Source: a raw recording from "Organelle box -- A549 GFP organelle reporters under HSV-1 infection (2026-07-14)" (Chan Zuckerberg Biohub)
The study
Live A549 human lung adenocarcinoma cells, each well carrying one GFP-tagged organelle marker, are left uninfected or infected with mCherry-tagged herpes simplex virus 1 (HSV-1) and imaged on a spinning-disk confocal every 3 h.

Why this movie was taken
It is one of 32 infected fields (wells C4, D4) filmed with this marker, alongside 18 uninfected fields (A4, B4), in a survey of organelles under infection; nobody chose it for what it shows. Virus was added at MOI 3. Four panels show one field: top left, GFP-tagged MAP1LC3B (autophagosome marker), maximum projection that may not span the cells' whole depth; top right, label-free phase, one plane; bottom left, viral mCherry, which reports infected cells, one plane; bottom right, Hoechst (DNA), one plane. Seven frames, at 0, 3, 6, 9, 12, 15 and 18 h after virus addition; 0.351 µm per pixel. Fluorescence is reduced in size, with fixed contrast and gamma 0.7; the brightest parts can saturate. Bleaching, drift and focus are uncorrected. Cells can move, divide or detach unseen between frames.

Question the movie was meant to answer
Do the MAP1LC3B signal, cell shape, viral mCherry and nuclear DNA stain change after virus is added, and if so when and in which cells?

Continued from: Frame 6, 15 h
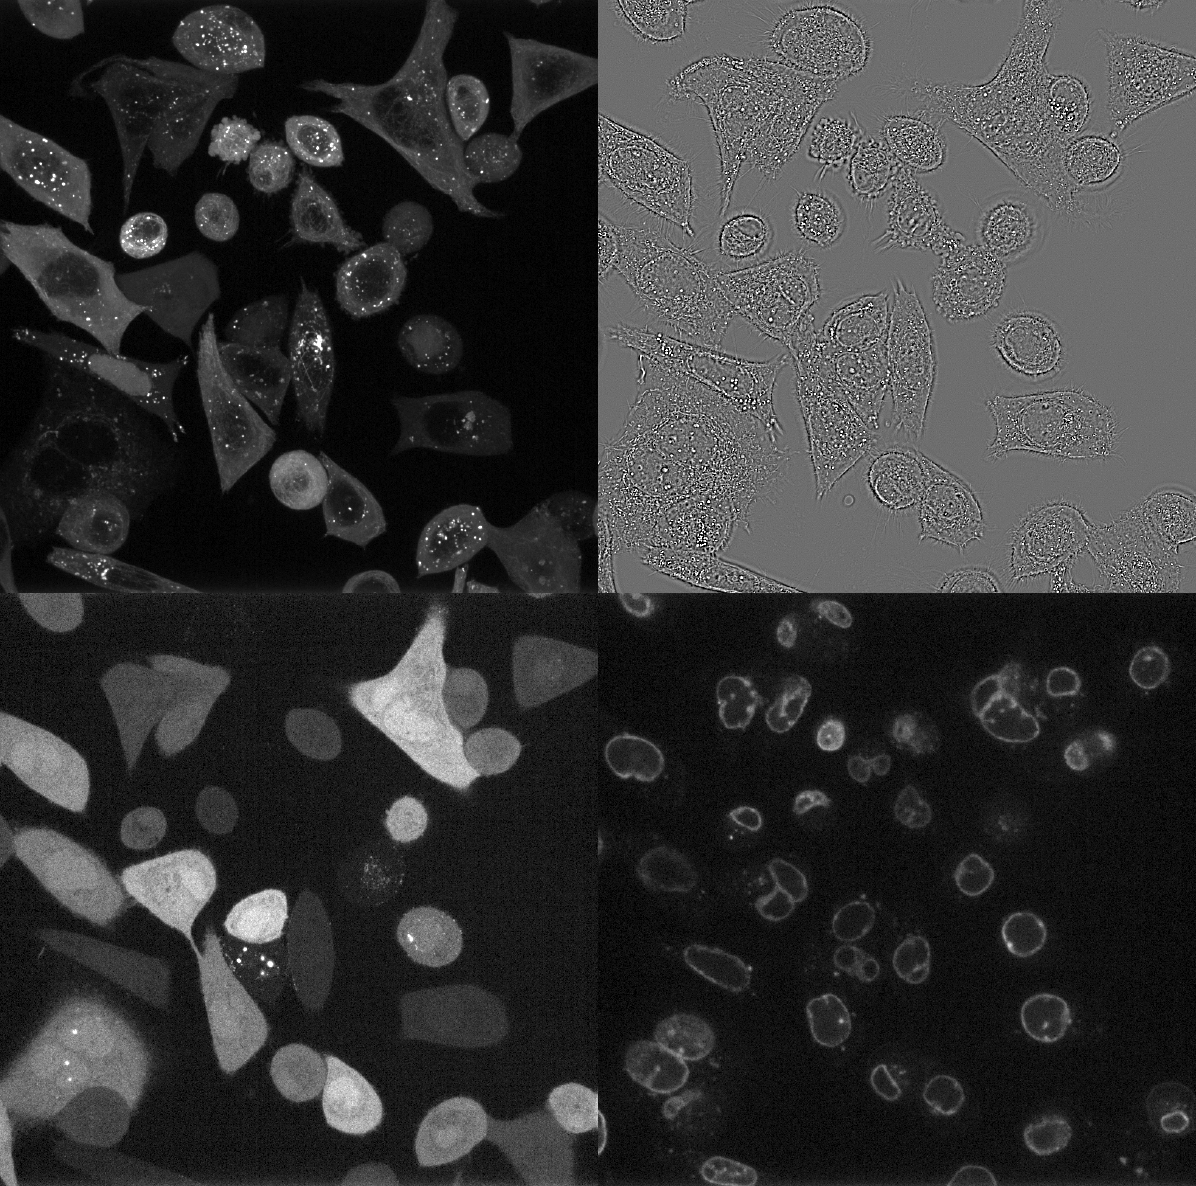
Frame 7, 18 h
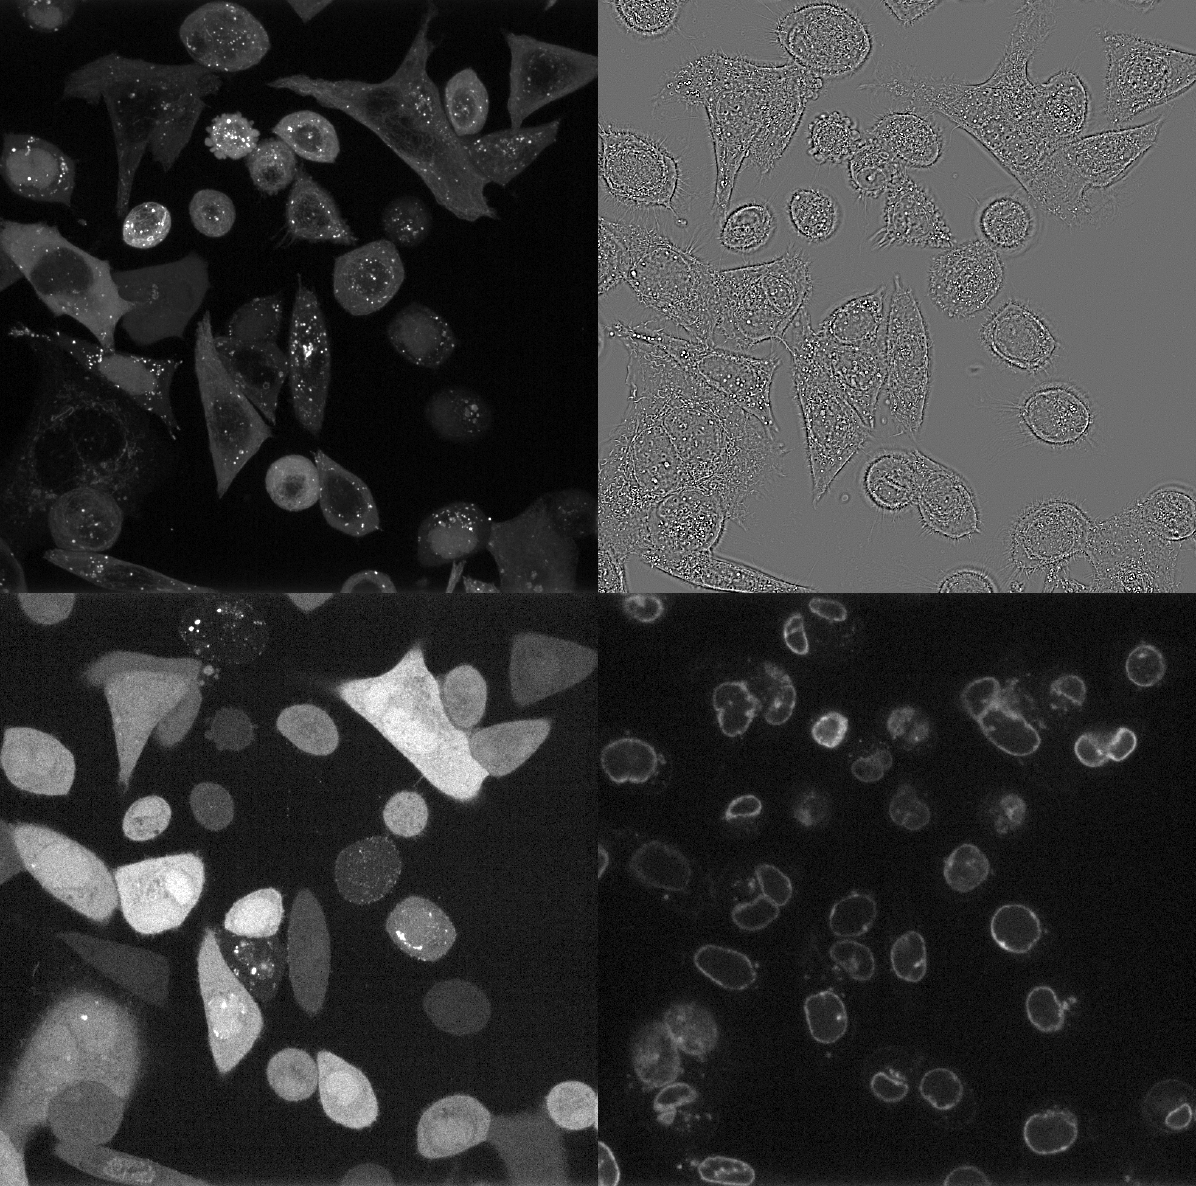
By 18 h nearly every cell expresses viral product, and most remain attached and intact, so the infection is late but not broadly lytic, although the cells now cover only about half their original area. Two cells at upper centre remain mCherry-negative and keep interior Hoechst, so chromatin loss to the rim goes broadly with viral expression. The oval cell at the top, which had only very faint dots at 15 h, now carries large and fine mCherry dots, many over its two nuclei, with little diffuse signal; the blebbed cell turns weakly diffuse. In the pair cell, bright mCherry gathers into an arc just inside the nuclear rim. This could be material at the nuclear envelope or nuclear aggregates, but it does not show particles leaving. The pair cell's partner has exchanged central dots for scattered ones, though a shift in focal plane may contribute. The long central cell, diffuse at 15 h, has gained nuclear spots, and so has one at the lower left edge, so spots can also follow diffuse expression.

Infected cells still remodel: the right-hand polygonal cell rounds up, yet the round cell beside the fused body re-spreads, so rounding is reversible.

LC3B puncta fade in the top cell and the pair's partner but increase in the re-spread cell. LC3B also fills the nucleus in the left-edge and lower-right cells, extending the 15 h observation; in the left-edge cell the cytoplasm dims as the nucleus brightens, as expected if soluble LC3B redistributes.

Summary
HSV-1 delivers its genome to the nucleus and turns the cell over to viral expression, DNA replication and particle assembly. LC3B reports a competing process, the balance between making and clearing autophagosomes. At 0 h the cells were spread, with textured nuclei, uneven basal puncta and no mCherry. By 3 h they had begun to retract and their Hoechst had dimmed, when only one already rounded cell was faintly positive. At 6 h three cells were clearly positive and about half a dozen barely so, roughly half the cells were positive at 9 h, most at 12 h and nearly all at 18 h, out of step with one another. From 6 h, nuclei plainly lost interior Hoechst texture and kept a thin rim, consistent with replication compartments pushing host chromatin outward (PMC6832731). LC3B puncta signal rose at 6–9 h, then fell overall while persisting or increasing in some cells. Most cells stayed attached and intact, some rounding, one re-spreading and several groups probably fusing.

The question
Yes: all four signals change, and differently from uninfected wells. mCherry onset is clear cell by cell (3 to 18 h). The area covered falls 9% by 3 h, about a quarter by 6 h and almost half by 18 h, whereas cells in two uninfected fields spread, divided and stayed mCherry-negative. Rim-confined Hoechst appears in about a quarter of measurable nuclei by 6 h and over half by 18 h, but almost none in controls, whose stain does not dim by 6 h; bleaching or handling alone therefore cannot explain it. Summed puncta signal peaks at 9 h, about a quarter above 0 h, and drops well below it by 18 h; in controls it is already falling by 6 h. Puncta do not simply track mCherry: several cells (the oval cell, the pair's partner, the top cell) are richest in puncta near mCherry onset and then lose them, but the left-edge cell gains them later. Puncta cannot distinguish autophagosome formation from clearance, and only a few fields were compared.

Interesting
1. A few cells show mCherry dots with little diffuse signal (the cell below the bright oval one at 15 h, the top cell at 18 h), while most are diffuse. This could reflect differing stages, tag cleavage, a mixed virus stock or nuclear aggregates, which some capsid-protein tags produce (PMC3432071). The pattern is clear, its cause unknown. Plaque-purify the virus, image every 15 minutes and stain capsids.

2. LC3B fills the nuclei of at least four infected cells (two at 15 h, two more at 18 h) while, where measured through the change, cytoplasm dims. The change is well supported here; comparable nuclear excess was weak and rare in two uninfected fields. Soluble GFP-LC3 is normally nuclear-enriched in COS-7 and HeLa cells (PMC2843706), yet another HSV-1 study saw no nuclear GFP-LC3 at 6 h (PMC12294389). Altered nuclear transport or retention is a guess. Take z-stacks, and compare lipidation-deficient LC3B with free GFP.

3. Three neighbours at upper right apparently become one multinucleate body by 9 h, two left of centre by 12 h, as mCherry confined to one comes to surround both nuclei, and two at the top by 15 h. Viral glycoprotein-driven fusion is likely but was not caught happening. Mix cells carrying different cytoplasmic labels, image faster, and sequence the virus for syncytial mutations in gB or gK.

